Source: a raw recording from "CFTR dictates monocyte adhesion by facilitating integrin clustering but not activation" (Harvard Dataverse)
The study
The authors ask how CFTR, the protein mutated in cystic fibrosis, affects monocyte adhesion and the integrins that mediate it. Flow-chamber recordings were made on three days, with or without the chemokine CCL2 and with 0, 10 or 50 µM CFTR inhibitor.

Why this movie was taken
It is one of many fields recorded to compare these conditions, and was not chosen for what it shows. Here: 10 µM inhibitor (compound and timing not recorded), no CCL2 (inferred from the folder label), 15 September 2022. The paper describes a chamber coated with P-selectin and ICAM-1. Cell source, shear stress and time since flow began are not known. "Adherence" names the assay, not each cell's behaviour. Transmitted light with DIC-like relief; nothing is fluorescent, so integrins cannot be seen. Dark bands at top and bottom appear to be channel walls. Flow runs right to left (inferred from motion). 30 raw frames, 0.1 s apart (rate inferred), 0 to 2.9 s; 512 × 512 pixels, about 0.97 µm per pixel (inferred). Fixed contrast, no registration. Cell density differs between fields.

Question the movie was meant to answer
How do individual monocytes behave on the coated surface under flow in this condition?

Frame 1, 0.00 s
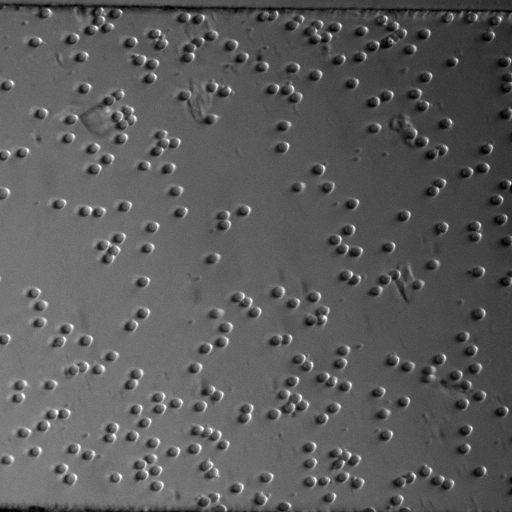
These are monocytes in a flow chamber that mimics an inflamed vessel wall, with P-selectin and ICAM-1 standing in for the endothelium. In work on leukocytes generally, PSGL-1 on the cell's microvilli forms fast, short-lived bonds with P-selectin, so the cell rolls as bonds break at its rear and form at its front. β2 integrins such as LFA-1 then bind ICAM-1. In their bent, low-affinity state they hold poorly; PSGL-1 signals can partly extend them, and chemokines such as CCL2 push them toward high affinity and arrest. With CCL2 absent here, the experiment asks whether monocytes given a CFTR inhibitor slip, roll or stop.

At this moment the surface already carries a couple of hundred monocytes, so capture was well under way before recording began. Nearly all are round and sharply focused at one plane, consistent with cells held at or near the coating but not spread or crawling. Many sit in pairs, short chains or small clusters, perhaps because attached cells help catch passing ones, though clumping before entry is equally possible. A few blurred cells are probably moving or above the surface. A single frame cannot separate rolling from firm arrest, and integrin state remains unseen.

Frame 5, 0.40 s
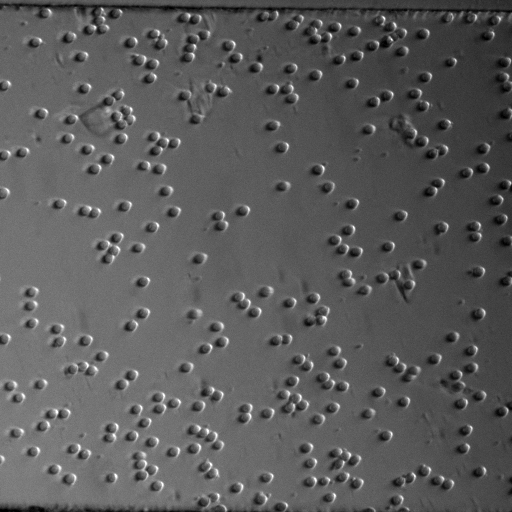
The monocytes share one flow but behave differently: many hold their place while others travel downstream. That argues that bonds to the coating, rather than flow alone, set each cell's speed. Among sharply focused cells, the quickest cover about 10–15 µm in 0.4 s, roughly 25–40 µm/s and a little over one cell diameter; others creep a few micrometres. Those I could follow advance fairly steadily, consistent with rolling on rapidly renewed PSGL-1–P-selectin bonds. A blurred cell goes faster, about 50 µm/s, and probably lies higher in the flow with few or no bonds. Without the shear stress, fast rolling cannot be separated from drift just above the surface.

The still cells may be held by β2 integrin–ICAM-1 bonds, but 0.4 s is too short to tell arrest from a pause. Neighbours within several pairs move at different speeds, and one cell closes on a stationary pair, so some groupings are chance encounters rather than pre-formed clumps.

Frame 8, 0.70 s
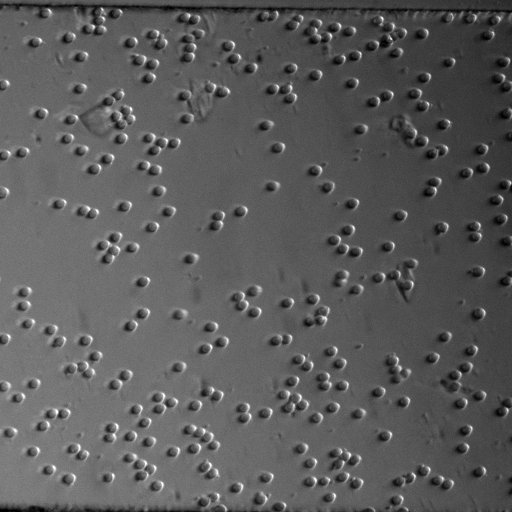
Contact with a held neighbour does not reliably stop a moving monocyte here. In one touching pair, one cell stays put while its partner advances about 5 µm past it. Another cell travels about 10 µm downstream along a held cluster in 0.3 s without visibly slowing. Any cell–cell bonds in these contacts are therefore weak, brief or absent, and each cell's grip on the coating probably matters more. Elsewhere a pair advances together at about 20 µm/s, from either linkage or similar speeds.

The mix of behaviours persists: many monocytes remain in place, while the faster sharply focused ones still move at 25–40 µm/s and the blurred cell keeps about 50 µm/s. Individual cells now also switch. A solitary cell that had not moved since the start lets go and drifts off at 15–20 µm/s, and another that had been travelling at about 22 µm/s nearly halts. Such stop-and-go fits a few P-selectin bonds breaking and reforming, which is harder to explain by drift above the coating alone. Whether the halted cell is arrested or pausing is open, and one field cannot show an inhibitor effect.

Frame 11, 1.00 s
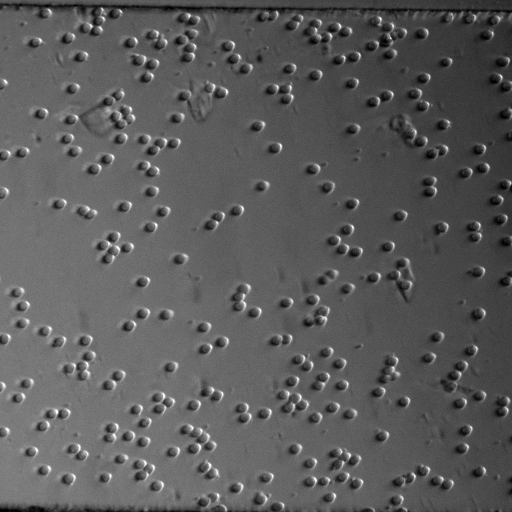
Monocytes span a range of speeds rather than splitting cleanly into held and free, and some cross from one state to another. Many stay fixed, some creep at about 7–15 µm/s, and the faster sharply focused cells keep near 35 µm/s. One explanation is that the number or lifetime of P-selectin bonds varies from cell to cell and from moment to moment, though height above the coating could add to the spread.

One cell that had held its place is now swept off. A neighbour has just slid past it, touching; the neighbour pulls ahead at about 50 µm/s and the formerly held cell follows, reaching about 35. A push may have broken its last bonds, but spontaneous release is equally possible. The reverse also happens: of two cells that had advanced side by side at about 22 µm/s, one almost stops while the other keeps going, so they were not firmly linked.

A moving cell reaches a held cluster and passes along its edge at about 30–35 µm/s, with slight sideways deflection but no sustained slowing. The near-stop is too recent to call integrin-mediated arrest.

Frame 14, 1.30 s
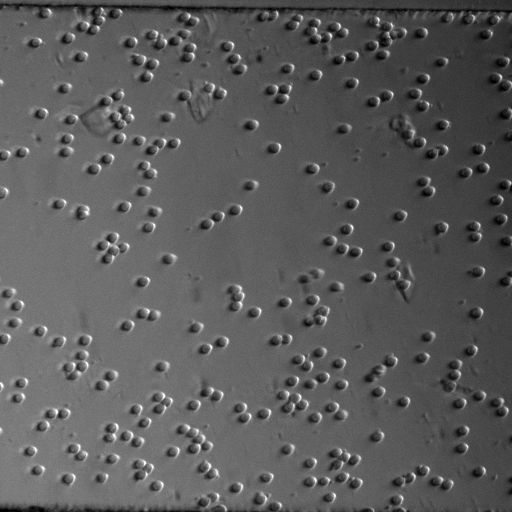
The monocytes' small groups keep reshuffling, because each cell largely follows its own grip on the surface and neighbours do little to bind them together. In one touching column of three, the middle cell stays fixed while one partner slides past, averaging about 30 µm/s but slowing, and the other creeps forward at about 10 µm/s. Two cells leave a held neighbour at roughly 30–50 µm/s, and in another touching pair one member moves off while the other stays. Such departures show that contact need not become a lasting cell–cell bond.

New encounters offset these separations: one cell travelling at about 40 µm/s reaches a stationary monocyte and now touches it, while another overlaps its neighbour. Their outcomes are open.

Steady movers across the field quicken together, from about 23 to 30 µm/s. A change shared by so many cells points to the flow, or to uneven frame timing, rather than to their bonds. Against that trend a solitary mover brakes, from about 22 to 10 µm/s, probably as it gains bonds, while two cells that had been fixed for a second begin to slip. Adhesion is therefore changing within individual cells.

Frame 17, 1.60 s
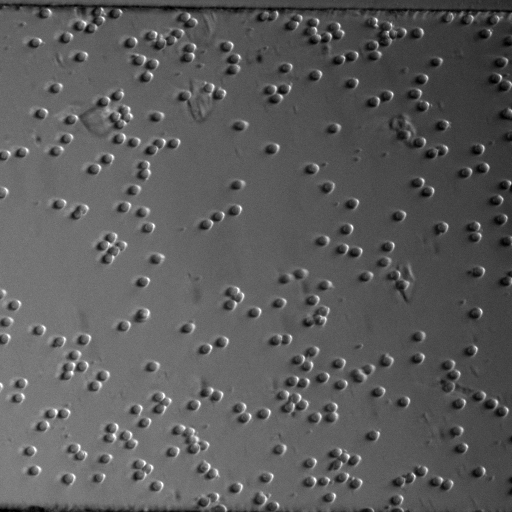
Some monocytes now do come to rest. The solitary mover that was braking stops and then holds its place, with no neighbour touching it, which points to bonds with the coating. Elsewhere the cell sliding past a held member of a small column stalls while overlapping it, falling from about 30 to 6 µm/s, so contact can also hold a mover at least briefly. In neutrophils, P-selectin alone can extend nearby β2 integrins within a second [PMC9692129], and ICAM-1 lengthens pauses in P-selectin rolling [PMC10164934]. Integrins could thus contribute even without CCL2, but selectin bonds alone could do this and neither is visible.

Other encounters remain passing contacts. A cell moving at about 35–40 µm/s reaches a held monocyte and now lies almost entirely over it. Two round cells cannot share that space at one height, so the mover is probably riding over its neighbour; whether it stays is open. Two blurred cells side by side drift apart at roughly 50 and 65 µm/s, so they are not firmly linked and are probably higher in the flow. A cell fixed since the start also lets go, reaching about 15–20 µm/s.

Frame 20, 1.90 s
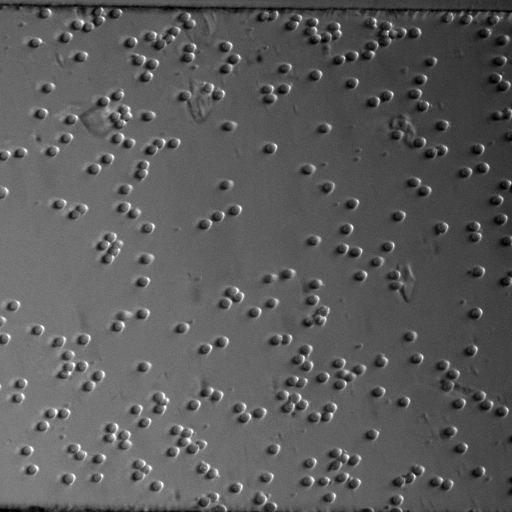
The monocyte that lay over a held neighbour was not captured. It has emerged downstream, now blurred and travelling at about 50–60 µm/s, up from 35–40 before the encounter, while the cell beneath stayed put. This supports passage above the coating. Probably the encounter lifted it into faster fluid, so any surface bonds it had were too weak to keep it down.

Another overlapping pair has come apart, one cell moving at about 45 µm/s and the other nearer 28. In a small cluster, one monocyte slips past its neighbours at about 25 µm/s while a nearby cell holds its place. One mover, at roughly 28 µm/s, has just drawn up to a held cell; its outcome is open.

Sharper cells travelling alone still cover about 25–40 µm/s, but several others have come nearly to rest away from any neighbour, two from about 15–20 µm/s. The cell that stopped earlier has not moved again, and the one stalled against its neighbour barely advances. Against these, a creeping cell breaks free and speeds up. Stops and releases thus run side by side, as expected if cells hang on by few bonds; which receptor holds them is unseen.

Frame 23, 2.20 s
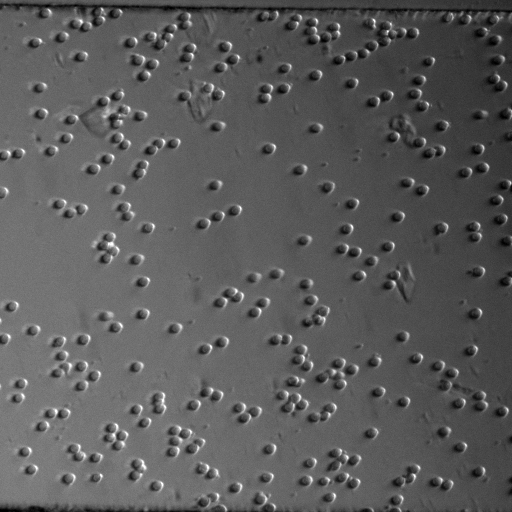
The monocytes' grip on the coating, more than their contacts, still governs who stays, and a second crossing probably takes place above the surface. A blurred cell beside a held cluster advances at roughly 45 µm/s and now overlaps a stationary member, while the cluster keeps its arrangement. The cell that crossed a neighbour earlier stays blurred at 55–60 µm/s, so it shows no sign of re-tethering.

Contact has mixed effects on speed. One mover touching a held monocyte deflects sideways around it at about 20 µm/s without stopping, perhaps braked by collision rather than bonding, whereas the cell that stalled over its neighbour is still nearly motionless. Elsewhere a blurred cell leaves a stationary partner at about 50 µm/s. Another mover, at about 30 µm/s, has just reached a held cell; its fate is open.

Solitary cells keep changing state. One slows from about 18 µm/s to rest, and others that stopped earlier remain where they halted, now for half a second or so. Meanwhile a cell that had crept or held for most of the movie runs at about 26 µm/s. Longer-lived selectin bonds or integrin bonds could account for the stops.

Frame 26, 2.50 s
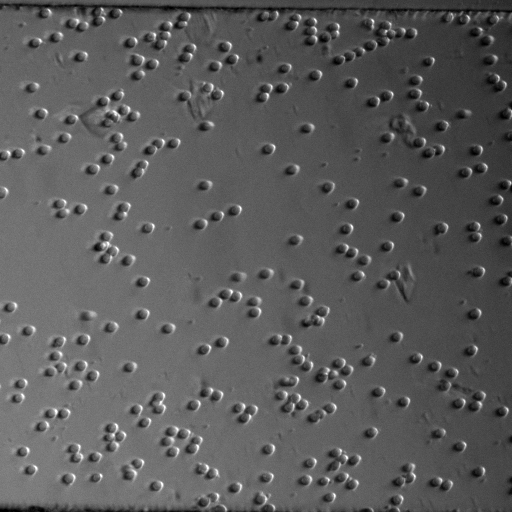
The monocytes keep passing one another, and several meet in overlap. In one small cluster a mover travelling at roughly 25 µm/s now lies partly over a held member, and nearby another has slid onto its neighbour at about 20. Two round cells cannot share that space at one height, so some movers probably climb over held cells, though at these slow speeds weak bonds or collision drag could be braking them. The cell that stalled against a neighbour about a second ago creeps free again at about 15 µm/s, so that hold was temporary.

Pairs also come undone: one cell shifts alongside its fixed partner at about 28 µm/s, and another leaves a held cell at nearly 20. The cell that crossed a neighbour earlier remains blurred at nearly 60 µm/s, still not re-tethered after about 0.6 s. Solitary sharp cells keep 25–40.

More movers settle: a solitary one slows from about 13 to 4 µm/s and two others nearly stop. Others restart, including one that paused for about 0.4 s and now moves at about 24 µm/s. Some stops are therefore pauses, while others have already outlasted half a second; integrin engagement remains an inference.

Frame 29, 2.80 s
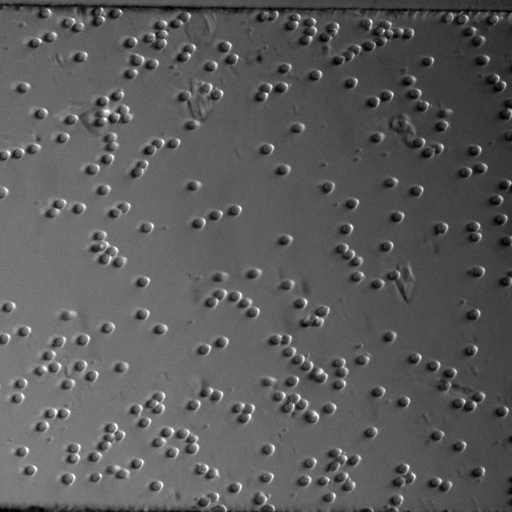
The monocytes' overlaps resolve by separation once more. In one overlapping pair, a blurred cell has left its held partner at about 55 µm/s; in another, the blurred member pulls ahead at just over 50 while its sharper partner moves near 24. The blurred leaders were probably riding over their neighbours, with few or no surface bonds. In a third pair the held cell itself gives way: a neighbour had crept up to touch it, and now both travel downstream at about 20–30 µm/s, as if the contact had helped to break its bonds. New overlaps have formed in two clusters, and a cell moving at about 30 µm/s has reached another cluster; their outcomes are open.

Over almost three seconds, the population remains a continuum: many cells fixed, some creeping at 5–10 µm/s, sharp movers mostly at 20–40, and blurred cells near 60. Cells also move along it: two more come to rest here, and one that halted at about 1.4 s has now stayed put for 1.4 s. Bonds that form and break within seconds could explain this, with height in the flow adding to the spread. Fixed cells may hold through integrins, selectins or both, and without a control this field cannot show what the CFTR inhibitor changed.

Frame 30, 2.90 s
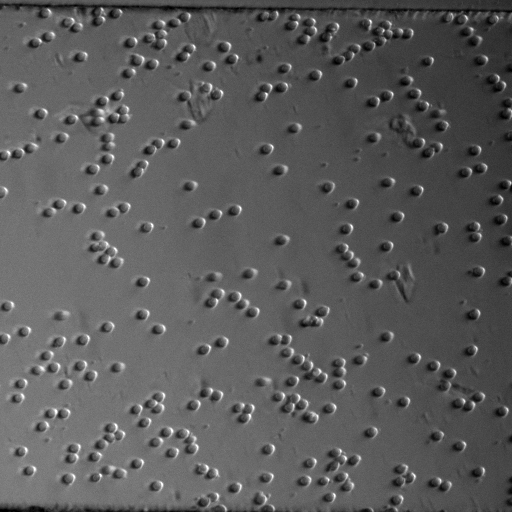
The monocytes end the recording as they began it, with neighbours differing in how firmly the coating holds them. In one chain, the middle cell slips downstream at about 25–30 µm/s between two cells that stay put, and in the adjacent pair one member moves at a similar speed across its fixed partner. One overlap from the last note resolves as its upper cell pulls off at roughly 40 µm/s. The blurred leader of another pair is now clear of its sharper partner, at about 70 against 28 µm/s, which again suggests it has few or no surface bonds.

Lone blurred cells still cover about 60 µm/s, while many sharp cells do not move. Encounters mostly ended in passing, with one temporary hold, but several solitary movers did come to rest and have not restarted, the longest for about 1.5 s. That fits transient P-selectin bonds, with or without local integrin help, in the absence of CCL2. A stop of this length may still be a pause, and three seconds cannot show whether it becomes lasting arrest. Whether CFTR inhibition altered adhesion needs the comparison fields.

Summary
Monocytes under flow move according to the balance between fluid drag and their bonds to the coating. In other work, PSGL-1–P-selectin bonds form and break quickly enough to support rolling, while activated integrins on ICAM-1 hold cells firmly. From 0 s, many monocytes stay fixed while others creep at about 5–10 µm/s or travel at 20–40. Blurred cells, probably higher in the flow, reach 50–65. Most contacts end in passing or separation, and a cell lying over a held neighbour at 1.6 s has left it by 1.9 s.

Adhesion changes within single cells as well as varying between them. Of about 250 objects followed from start to end, roughly half never exceed 4 µm/s and only 18 stay above 12 throughout, while nearly 50 pass between those ranges. A solitary cell travelling at about 22 µm/s stops near 1.4 s and stays put to 2.9 s. Conversely, a cell in a loose group holds for the first second, leaves by 1.6 s and then travels at about 30. Bonds and integrin states remain unseen. Steady movers also quicken together by about 30% around 1.1–1.5 s, which points to the flow or frame timing, so only changes against that trend speak clearly for adhesion.

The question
Partly answered. In this condition monocytes hold, creep, move near the surface, pass neighbours and often switch between these states. Cells fixed from 0.00 to 2.90 s show holding for at least three seconds. The frames at 1.00, 1.60 and 2.50 s show release; those at 1.00, 1.60 and 2.90 s show motion followed by a stop of about 1.5 s. Others paused for only about 0.4 s, so a longer stop may still be a pause. Stop-and-go favours intermittent bonds for the cells that show it, but steady movers could be rolling or drifting, and selectin holding cannot be told from integrin arrest. Any inhibitor effect stays open. A second field at the same dose, two without inhibitor, one at 50 µM and one with CCL2 contain almost only fixed or slowly creeping cells, none averaging above 10 µm/s. Since the two 10 µM fields differ so much, flow or timing may vary between recordings, and these fields cannot isolate the drug.

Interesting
First, many cells alternate between holding and moving. One slows from about 24 µm/s, pauses for 0.4 s, then runs on at 25–30; another that stops near 1.7 s stays almost still to the end. This could reflect small numbers of bonds breaking and reforming. In neutrophils, P-selectin extends β2 integrins near the contact within a second [PMC9692129], and ICAM-1 lengthens the stops of rolling cells [PMC10164934], so integrins may contribute without CCL2. I am sure of the motion, less of the cause. Longer tracking with P-selectin or β2-integrin blocking would test it.

Second, the cell that crossed a neighbour averaged about 48 µm/s in the first second, slowed to 38 as it sharpened, while others were speeding up, then reached 60 after crossing, blurred. Neighbours may lift cells away from the coating and limit capture. I am moderately confident; fast three-dimensional imaging at varied cell densities could test it.

Third, contact can hold or free a cell. One mover stalls beside a held neighbour for nearly a second before leaving, and another meeting held cells slows from about 30 to 16 and then 7 µm/s before speeding up to 20. Two held cells begin to move after a neighbour slides against them, near 0.7 and 2.5 s. Collision or weak cell–cell bonds could explain the stalls, and pushing the releases. Confidence is low from a few cases. Blocking PSGL-1 or L-selectin, with beads as controls, could separate these.

